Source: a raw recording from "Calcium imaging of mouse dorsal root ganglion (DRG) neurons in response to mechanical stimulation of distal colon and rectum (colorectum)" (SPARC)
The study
Colorectum, spinal nerves and attached T12 to S1 dorsal root ganglia (DRGs) are kept alive ex vivo in warm Krebs solution. The authors stimulate the colorectum mechanically (distension, mucosal shear) and chemically, and image sensory neurons to learn which respond and where they lie.

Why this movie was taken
It is one of many recordings made to survey responses by ganglion and stimulus. It shows the L6 DRG of mouse 20200130 (female, 15.7 weeks, saline group); the file name indicates mucosal shear, i.e. fluid flow along the colorectal lining. VGLUT2 sensory neurons express GCaMP6f (brighter when calcium rises); widefield. Only a small share of a ganglion's neurons serve the colon. Top: fluorescence as deposited, reduced in size. Bottom: same field, aligned, each spot's rise over baseline relative to its surroundings (black none, white 4%), lightly smoothed in space and time. It hides field-wide changes; focus shifts, movement or debris can light it up, and rings or crescents during shifts are probably dust. 175 frames, 0 to 34.8 s by the caption, one kept in 12, so brief events can be missed. The record's frame rate and pixel size don't fit this file; scale and stimulus onset are not recorded. The recording was not chosen for its content and may be uneventful.

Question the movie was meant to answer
Do any neurons in this ganglion change their calcium signal during the mucosal shear recording, and if so, which and when?

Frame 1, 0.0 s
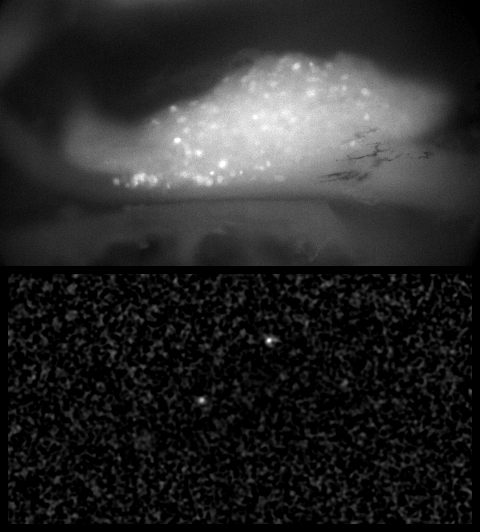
The L6 dorsal root ganglion holds the cell bodies of sensory neurons whose axons split, one branch running out to peripheral tissue and the other into the spinal cord. Colorectal afferents are a small minority among them. When flow shears the lining, mechanically gated channels in their endings should depolarise the terminal, and spikes travelling up the nerve can invade the soma, open voltage-gated calcium channels and brighten GCaMP6f. That makes each soma a readout of its distant ending, with the indicator's decay outlasting the spikes. The recording asks whether shear recruits any of these cells.

At the start the ganglion is mostly quiet. Dozens of VGLUT2 somata stand out along its lower margin and upper part, over a diffuse glow probably from deeper, out-of-focus cells and fibres. Their steady brightness may reflect indicator level, depth or resting calcium, so it does not show firing. Two compact spots, one near the upper edge and one in the ganglion's middle-left interior, are already above baseline, and neither coincides with the most conspicuous somata. They are probably two neurons with raised calcium, from spontaneous firing or input begun before recording. Stimulus onset is unknown, so neither can yet be tied to shear; their decay or recurrence will help test whether they are calcium transients.

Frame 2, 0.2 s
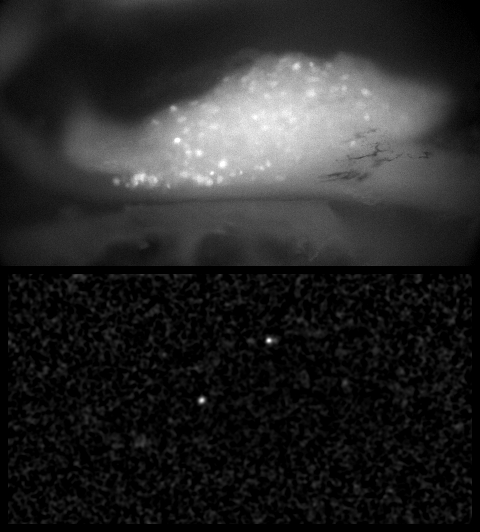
The same two neurons still hold raised calcium, and no other cell has clearly joined them. The interior cell's signal looks somewhat stronger than at the start, while the cell near the upper edge stays about as high. Persistence in place while the surrounding flicker changes makes chance noise unlikely. The interior cell may still be gaining calcium from continued spiking, but smoothing at the start of the record could also sharpen it, so I would not yet call this a new burst.

Lack of decay over 0.2 s says little about ongoing firing, because GCaMP6f in a large soma can stay bright for longer than that after spikes stop. A faint rise among the clustered somata at the lower left margin, and another well over in the ganglion's right half, appear in both frames but are too weak to count as responses. The rest of the visible population shows no recruitment, and neither active cell can yet be linked to shear.

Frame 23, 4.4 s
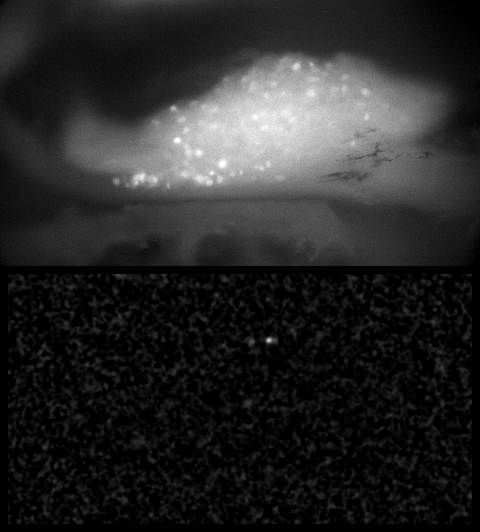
The interior neuron stops firing and clears its calcium while a cell at the upper edge stays loaded, so the two are not driven together. The interior signal is about 7% above its surroundings near 0.6 s, halves within about a second and reaches background by 2.4 s. That is the pace expected after spiking ends, since GCaMP6f in DRG somata returns to baseline within 1 to 2 s (PMC6513768). A faint return at 2.8 to 3.2 s fades again.

The upper-edge signal is probably two neighbouring neurons. The left one stays near 7% throughout, which needs repeated spiking because one spike's signal would have cleared. The sideways stretch is a second focus about one soma's width to the right, with its own timing: it is dark at 0.6 to 0.8 s and clear by 1.8 to 2.0 s.

A weaker cell in the ganglion's right half rises at 2.0 to 3.0 s and fades by about 4.0 s. No wider recruitment follows, so nothing yet points to shear.

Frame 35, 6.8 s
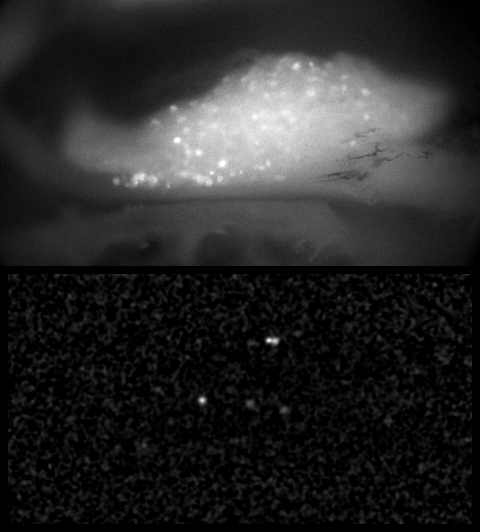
The interior neuron fires again. Its site is silent through 6.0 s, begins to rise at 6.2 s and is strong by 6.8 s, at the place where it lit before. A rise over a few tenths of a second, seconds after an equally clear loss, fits spikes reopening somatic calcium channels. The gap suggests intermittent bursting, either spontaneous or driven by its ending.

At the upper edge the left cell has declined only by about a third, while its right neighbour climbs steeply from 6.0 s until the two are equally bright. In the middle of the ganglion one weak site has been raised since about 4.6 s and another rises at 6.4 to 6.6 s, while the cell farther right brightens at 4.8 and 6.0 s.

The interior cell, the right upper-edge cell and one central site therefore rise within about half a second. The whole field also steps by about 4% of a soma's width at 6.2 s and stays there. A step that small should not produce rises that keep growing for half a second, but it leaves shared input a guess.

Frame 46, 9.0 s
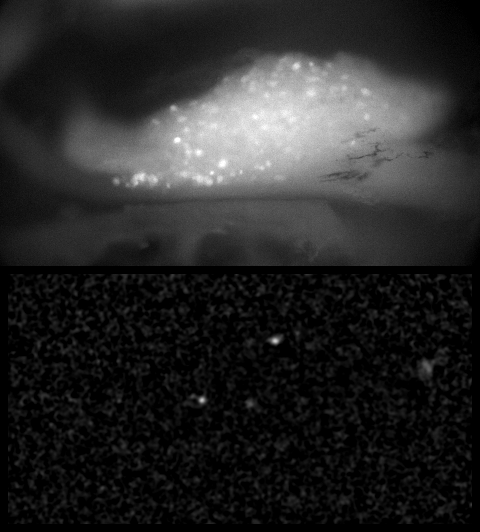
The interior neuron's second burst ends and a third begins. Its calcium falls from strong at 7.0 s to a trough at 7.6 to 8.2 s, then climbs through 8.4 s to a clear signal at 9.0 s. The companion just to its left is probably a different cell: it peaks at 8.0 to 8.2 s, when the interior cell is lowest, and is fading as the interior cell recovers. Its opposite timing argues against one soma changing outline.

The upper-edge pair also separates in time. The left cell loses about two-thirds of its signal between 8.0 and 9.0 s while its right neighbour stays high, so the apparent merging to the right is one neuron clearing calcium beside one that is still loaded.

One weak central site persists while its neighbour has faded by about 7.6 s. A broad patch grows in the tapering right end from 8.4 s and is strongest at about 9.0 s. It is roughly twice the width of the compact sites and rises slowly, as a deep, out-of-focus neuron might, though drifting material is also possible. The conspicuous somata remain unrecruited.

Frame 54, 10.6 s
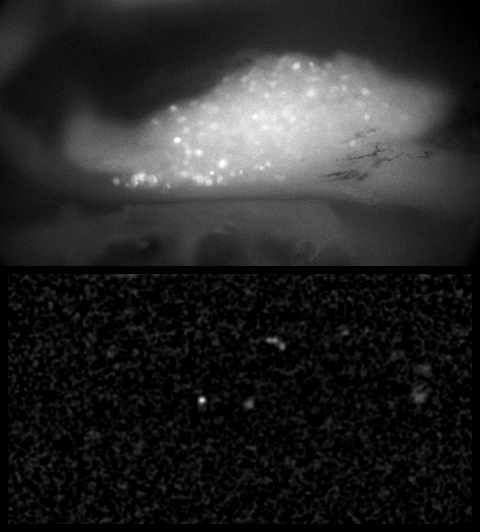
The interior neuron settles into sustained firing: its calcium has climbed to about 6% above its surroundings and holds there through 10.6 s, while the left companion fades by about 9.8 s. The weak central site to its right is also held, at about 3%, as low-rate firing could maintain.

The short chain at the upper edge is probably three neighbouring neurons active at once. The right cell is slowly losing calcium, the left one rises again at 10.4 to 10.6 s, and a third site, to the lower right, appears at 10.2 to 10.4 s. Each focus stands at its own place, about a soma's width or more from the next, so no calcium signal has to move.

A spot along the right part of the upper edge rises in the same few tenths of a second, and in the tapering right end the patch seen at 9.0 s fades while another grows below it. Shared input to so many sites is possible, but several cells firing irregularly will sometimes coincide. The conspicuous somata show no recruitment, and nothing yet points to shear.

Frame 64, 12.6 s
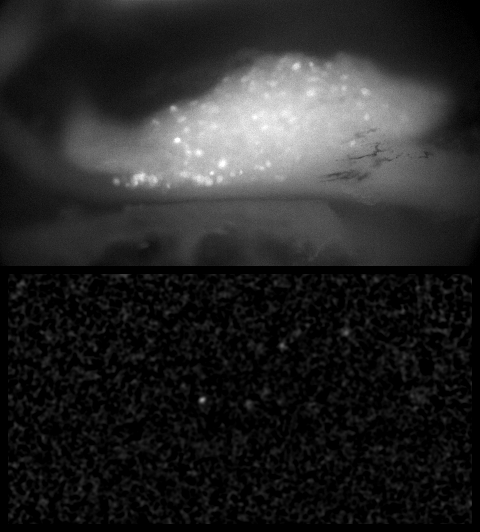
The active neurons change over without any wider recruitment. The interior cell stays strong to 12.2 s, where its signal is at its highest, then drops by almost half by 12.6 s, as expected when sustained spiking stops.

At the upper edge the left cell clears within about a second of its 10.8 s peak, the right one fades to background by about 12.2 s, and the lower-right neighbour rises again to peak at 11.8 to 12.0 s. A fourth, lower site brightens briefly at 11.2 to 12.0 s. The chain, cluster and final single point are therefore probably successive combinations of adjacent neurons, each with a fast rise and slower fall.

The cell farther right fires at 11.0 s and again at 12.0 s, dimming by 12.6 s. Several signals fall together at 12.2 to 12.6 s because their bursts had peaked within half a second of each other; a common input ending would look similar, so I leave that open. The weak central site declines from 10.6 s but has not vanished. The conspicuous somata stay unchanged, and nothing ties the activity to shear.

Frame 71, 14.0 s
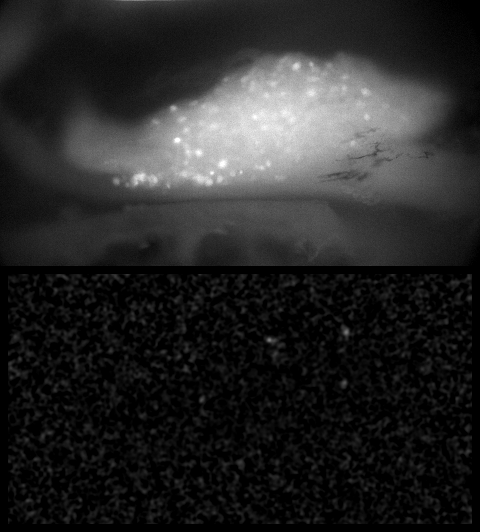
The interior neuron ends the bout it had held for about five seconds. After the fall at 12.6 s its calcium levels out and partly recovers at 13.0 to 13.4 s, then declines to near background by 14.0 s. A last few spikes followed by silence would give this course.

Meanwhile a small group fires together. The right and lower upper-edge cells begin to rise at about 13.2 s and the left one at 13.4 to 13.6 s, which makes the pair look irregular. A cell along the right part of that edge, already active at 12.6 to 12.8 s, rises again to a peak at 13.8 s, and the cell farther right, seen at 12.0 s, also peaks at 13.8 s. All are at places that were active before, and they are already dimming at 14.0 s.

Five cells rising within half a second could share an input, such as a brief stimulus to neighbouring endings. Chance overlap among irregularly firing cells is also possible, and with no stimulus time I would not choose. The conspicuous somata show no clear response, so shear recruitment remains unsupported.

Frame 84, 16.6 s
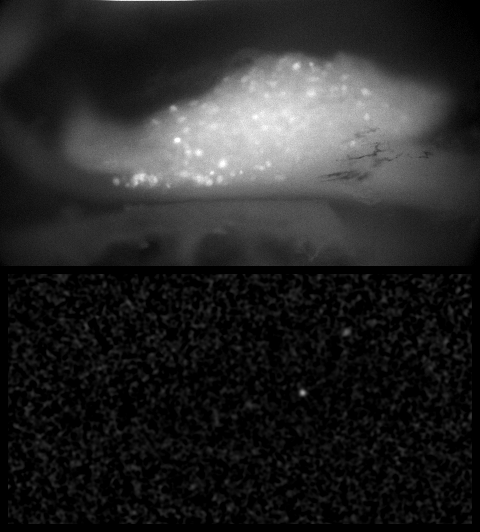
A new neuron becomes active right of the ganglion's centre. It rises at 14.2 s, clears by about 15.0 s, rises again to a strong signal at 15.8 s, halves by 16.2 s and is strongest at 16.6 s. Each rise takes a few tenths of a second and each fall is slower, as expected when short bursts load the soma with calcium that is then cleared. It had shown no signal before 14 s, so it is the first clear late recruit.

The separate spot at 14.8 s, about two soma widths to the lower right, is probably a second cell firing once, since it peaks while the first is between bursts. At the upper edge the left cell finishes clearing as the lower-right neighbour fires at 14.4 to 14.8 s and then decays, so the apparent step sideways is one neuron following another.

The cell on the right upper edge fires again at 16.2 to 16.6 s. A broad patch in the tapering right end is raised near 14.8 s. The interior cell falls silent after 14.2 s. Late recruitment could follow a stimulus, but none can be timed here.

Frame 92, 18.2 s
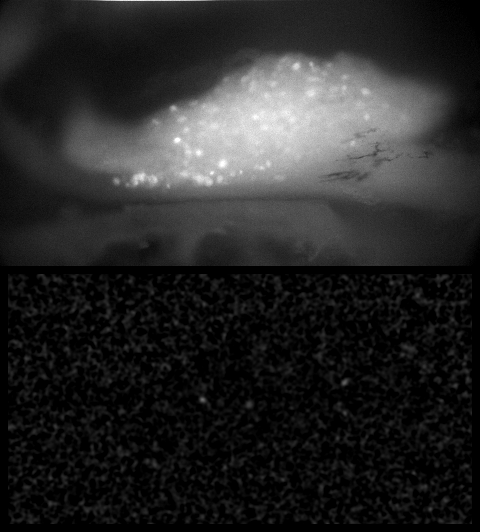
Brief bursts pass from cell to cell, with no sustained recruitment. The neuron right of centre stops firing after 16.8 s, and its calcium halves in about 0.4 s and is near background by 17.6 to 18.0 s. That smooth fall is what GCaMP6f gives after a short train of spikes.

As it clears, the right upper-edge cell rises from about 16.8 s, peaks at 17.4 to 17.6 s and is nearly gone by 18.2 s. The cell farther right also fires, peaking at 17.0 s and rising again at 18.2 s. A faint broad patch returns in the tapering right end. No movement of the tissue accompanies these changes, so separate neurons firing on their own schedules is the better reading.

At 18.2 s the interior cell has risen within 0.4 s to about 3 to 4% above its surroundings. In this kind of preparation a single spike usually gives more than 3% (PMC6513768), so one or a few spikes would be enough. The weak central site beside it is up as well. The conspicuous somata remain unrecruited, so nothing here supports a shear response.

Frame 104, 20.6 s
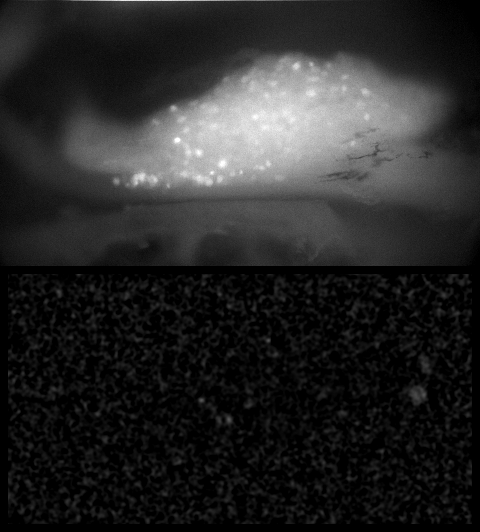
The small set of active neurons goes on firing in short bursts. The interior cell's rise clears by about 19.0 s and the cell farther right, which peaks at 18.4 s, clears over the same time, as single spikes or very short trains would.

At the upper edge the left cell fires at 18.6 s and again at 19.8 to 20.2 s, and the lower cell rises with it each time, peaking at about 18.8 s and 19.8 to 20.0 s. The two are more than a soma's width apart and each keeps its place, so two neurons with related input fit better than one shape that moves, though two near-coincidences are little evidence of coupling. The right upper-edge spot also fires at 19.6 to 19.8 s.

In the tapering right end the lingering upper patch is joined from about 20.2 s by a rounder one just below it, and both are present at 20.6 s. Two coexisting patches argue against one piece of tissue stepping downward; blurred, deep neurons are possible, but their slow, broad signals are not diagnostic. The interior cell is rising again at 20.6 s, and a separate faint spot lies to its lower right. The conspicuous somata remain unrecruited.

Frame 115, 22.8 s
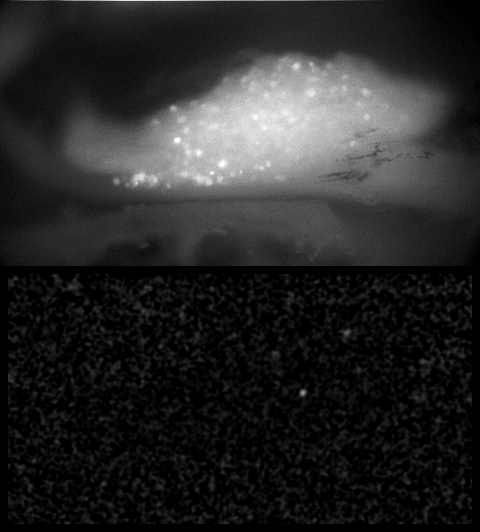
The lower upper-edge neuron gives its clearest calcium transient so far. It rises from 21.0 s, peaks at 21.6 to 21.8 s at 4 to 5% above its surroundings and declines to a weak signal by 22.8 s, as a short burst followed by clearance would. The vertical pair at 22.0 s appears because the right upper-edge cell above it fires just afterwards, peaking at 22.0 to 22.2 s, so this is two neighbouring cells in succession.

The cell right of centre fires twice: it rises at 20.8 to 21.2 s, clears over about a second to background by 22.4 s, then rises within 0.4 s to a strong signal at 22.8 s. Its spot is about as wide as the ganglion's smaller labelled somata, and the quick rise with slower fall fits spiking better than a sensor fault.

The cell farther right fires briefly at 22.2 s and the right upper-edge spot at 22.6 to 22.8 s. The lower right-end patch holds until about 22.6 s and then fades, and the interior cell's burst, which peaked at 20.8 s, is nearly over by 21.4 s. The conspicuous somata show no recruitment, so a shear response remains unsupported.

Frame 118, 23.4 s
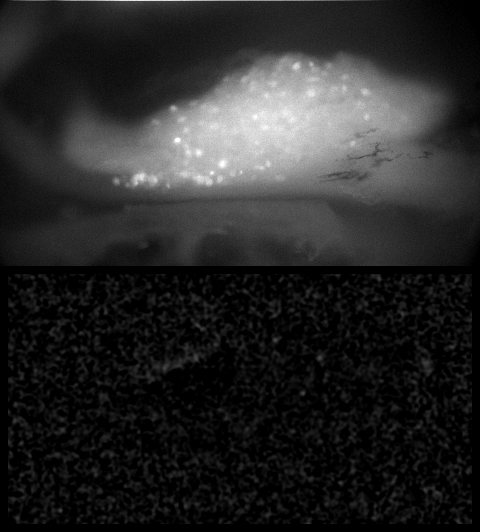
The ganglion's left half dims briefly, but this is probably not neural and not a shift of the tissue. From 23.0 s the dark area just outside the upper-left margin brightens by about 1%, and from 23.2 s the tissue inside it loses up to about 1%. That makes the slanted bright-and-dark pair along the outline. The somata and margins keep their positions to within a few per cent of a soma's width, and calcium would change in separate, rounded cells. A faint, out-of-focus veil or change of light crossing the left side fits better; its source is a guess.

The neuron right of centre holds strong calcium to 23.0 s and then clears to a weak signal by 23.4 s. It lies outside the shaded area and falls at the pace of its earlier bursts, so the end of spiking explains it. The cell on the right upper edge clears over the same time after its 22.6 to 22.8 s burst, and the right upper-edge neuron of the main cluster is beginning to rise. The conspicuous somata remain unrecruited.

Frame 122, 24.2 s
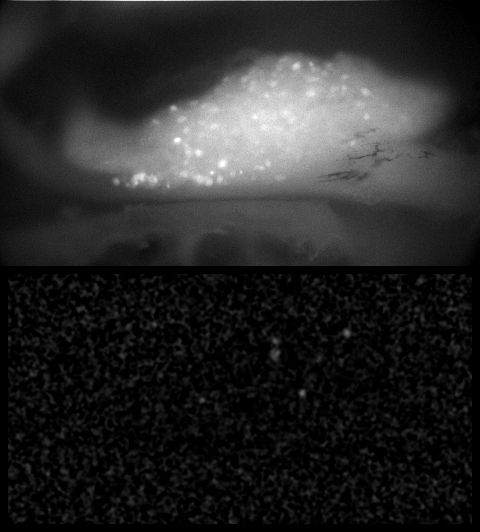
As the passing shade clears, several of the known neurons begin new bursts. The dimming moves from the upper to the lower part of the ganglion's left half, reaching the lower margin at about 23.6 s and lifting by 24.0 s. Tissue positions do not change measurably, so this is a veil or light change rather than bending of the ganglion.

The right upper-edge cell has been active since about 23.4 s, and the lower cell beneath it starts to rise at 24.0 s, giving the vertical pair. The spot farther along the right upper edge rises at 24.0 s and strengthens, and by 24.2 s the right-of-centre and interior cells have both risen within about 0.2 s. Two of these sites lie well outside the shaded area, and all have fired before without any shading, so the shade is unlikely to have produced the signals.

Four cells rising within half a second could share an input, or simply overlap by chance, as irregularly active cells must at times. The conspicuous somata remain unchanged, and without a stimulus time shear recruitment stays unsupported.

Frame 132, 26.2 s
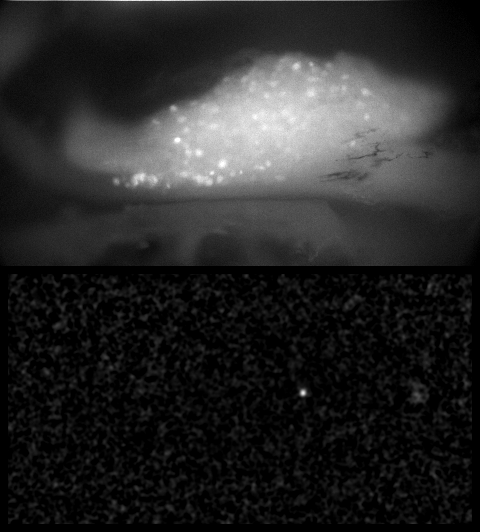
The neuron right of centre now fires more strongly than at any earlier time. Its calcium builds from 24.2 s to a first peak at about 25.0 s, falls by half at 25.6 s without clearing, then climbs to a higher level by 26.2 s. Two bursts close together, the second starting on calcium left by the first, explain this summation. In DRG somata GCaMP6f signals begin to add up once spikes come faster than about one every 2 s (PMC6513768), so its firing has probably become more frequent. At rest the cell is scarcely brighter than the surrounding glow, which explains why no distinct soma marked the spot.

The other cells follow their own courses. The lower upper-edge cell peaks at 24.4 to 24.6 s and is low by about 25.6 s, the right upper-edge spot dips at 24.8 s, fires again at 25.2 s and has largely cleared by 26.2 s, and the interior cell's burst at 24.4 s is over within a second. The lower patch in the tapering right end grows from about 25.0 s. The conspicuous somata remain unrecruited, and nothing links these changes to shear.

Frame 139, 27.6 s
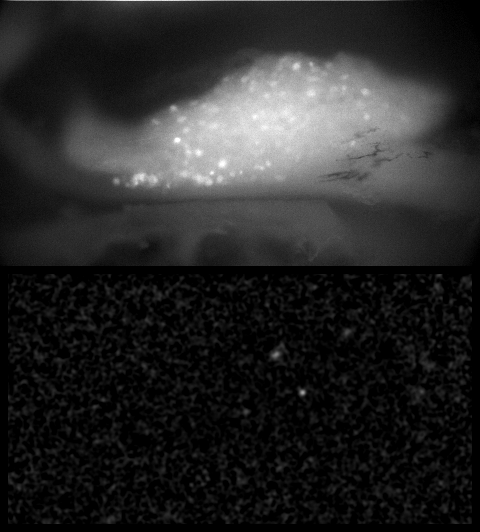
The neuron right of centre is slowly losing its raised calcium. It peaks at about 26.4 s, at roughly 7% above its surroundings, drops by a third by 26.8 s, recovers slightly at 27.2 s and is weaker but still clear at 27.6 s. Continued spiking at a falling rate would clear calcium in this stepped way, and the cell has now stayed active in one place for over three seconds.

At the upper edge, the lower-right and lower cells rise together at 26.6 to 27.0 s. The lower-right one decays within a second while the lower one keeps firing to 27.4 s. That is why an oblique pair gives way to its lower-left member. The right upper-edge spot fires at 27.0 to 27.4 s and the cell farther right, briefly, at 27.0 to 27.2 s.

In the tapering right end the upper patch reappears while the lower one declines. Several cells rise within half a second, so a shared input is possible, but they then part company. The conspicuous somata still show no recruitment, and a shear response remains unsupported.

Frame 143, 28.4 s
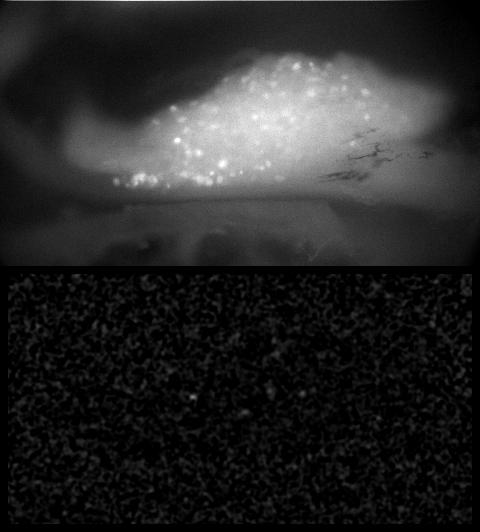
Most of the active neurons clear their calcium while one cell in the left interior fires. The rise at 28.0 to 28.4 s is not at the interior site but about a soma's width and a half to its left, where the small companion appeared at 8.0 s. It builds over half a second to about 3%, so this second cell is probably active in its own right, and the interior cell itself stays silent.

The whole field makes another tiny step at about 28.2 s, reversing much of the one at 6.2 s. The left companion was already rising at 28.0 s, so the step does not obviously cause its signal, though it makes this small rise less secure.

The right-of-centre neuron falls steadily to a weak signal by 28.2 s, the course of calcium clearance, and is just beginning to rise again at 28.4 s. The lower upper-edge cell and the right upper-edge spot also decline. A diffuse central patch at 28.2 to 28.4 s is too faint to count. The conspicuous somata remain unrecruited, leaving shear unsupported.

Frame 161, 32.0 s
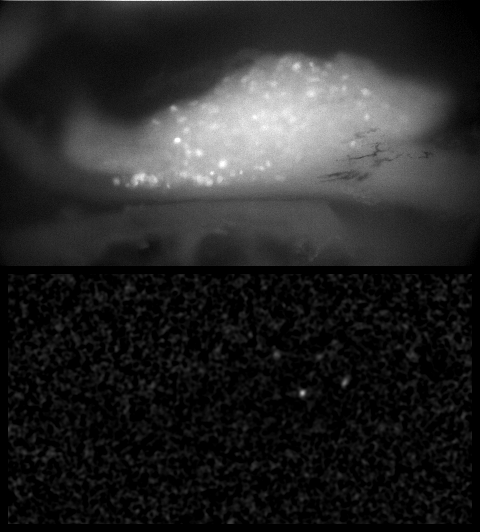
The neuron right of centre fires repeated bursts and again dominates the ganglion. It peaks at about 28.8 s, falls by half at 29.2 s, peaks at 29.8 s, eases at 30.2 s, peaks at 30.6 s, clears most of its calcium by 31.4 s and is strong again at 32.0 s. Each rise takes 0.2 to 0.4 s and the long fall after 30.6 s is gradual. That is the pattern of bursts with calcium clearance between them, and a loss within about 0.8 s is compatible with GCaMP6f. The signal keeps one position and a soma-like width, so debris moving against the tissue is unlikely.

The left companion of the interior site fades from 28.6 s and is weak by 29.6 s; the interior cell itself does not fire. The cell farther right becomes active at about 30.2 s, peaks near 30.6 s and rises again to be clear by 31.6 to 32.0 s, slightly drawn out in outline. The lower upper-edge cell fires at 31.4 to 31.8 s. The conspicuous somata stay unrecruited, leaving shear unsupported.

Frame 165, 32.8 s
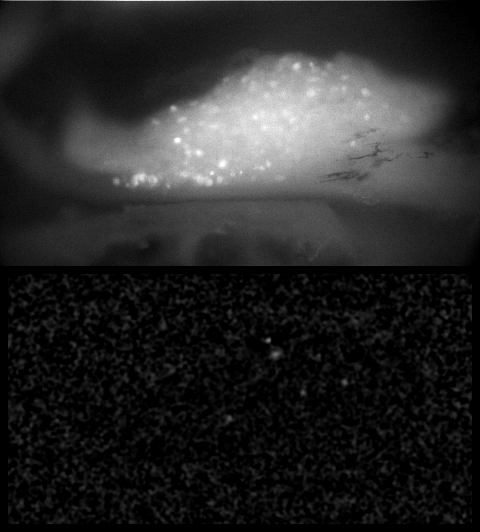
The neuron right of centre winds down while others take over. Its calcium falls steadily from strong at 32.0 s to about half by 32.8 s with no new rise, as expected once spiking slows or stops. The cell farther right peaks at about 32.4 s and is weaker by 32.8 s; its streak rounds into a compact focus, and noise on a weak signal could account for the change of outline.

At the upper edge the lower cell dips at 32.2 s, rises again by 32.6 s and then starts to decline. The sharp companion above it at 32.6 to 32.8 s stands where the left upper-edge cell fired earlier, so it is probably that neuron starting a new burst after more than ten seconds of near silence. The tissue does not shift at this time, so local displacement is not needed to explain the pair.

A faint spot at 32.6 to 32.8 s lies to the lower right of the interior cell, at the separate place that was also raised at 20.6 s; it is too weak to call a response. The conspicuous somata remain unrecruited, leaving shear unsupported.

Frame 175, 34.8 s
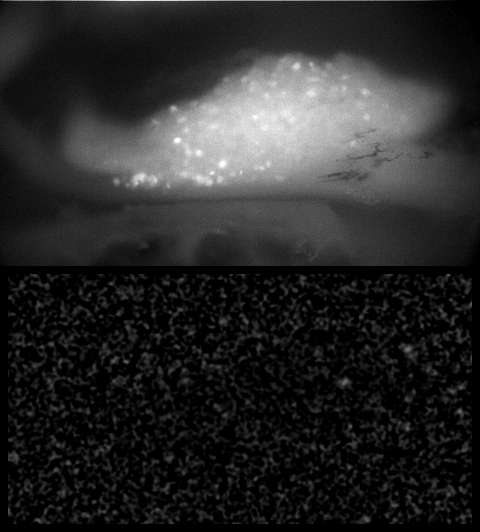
The ganglion ends the recording with one cell still active. The upper-edge pair clears from 33.0 s to near background by about 34.0 s, the rate at which GCaMP6f empties after a burst, so its disappearance is no argument against neurons. The right-of-centre cell fades by about 33.4 s and the faint spot near the interior site is gone.

The cell farther right keeps firing: it rises to a peak at 33.4 to 33.6 s, dips at 34.0 to 34.2 s and is raised again at 34.6 to 34.8 s. Short bursts about a second apart explain this better than displacement, because it stays in place. A patch toward the tapering right end at 34.8 s coincides with stronger grain everywhere, probably from less smoothing at the record's end.

Across the movie the conspicuous somata show no clear recruitment. A small group of dimmer cells fires instead, some from the start and some later, on largely independent schedules. That looks more like ongoing activity than one shared response. Brief or weak responses could have been missed, and without a shear onset none can be attributed to flow.

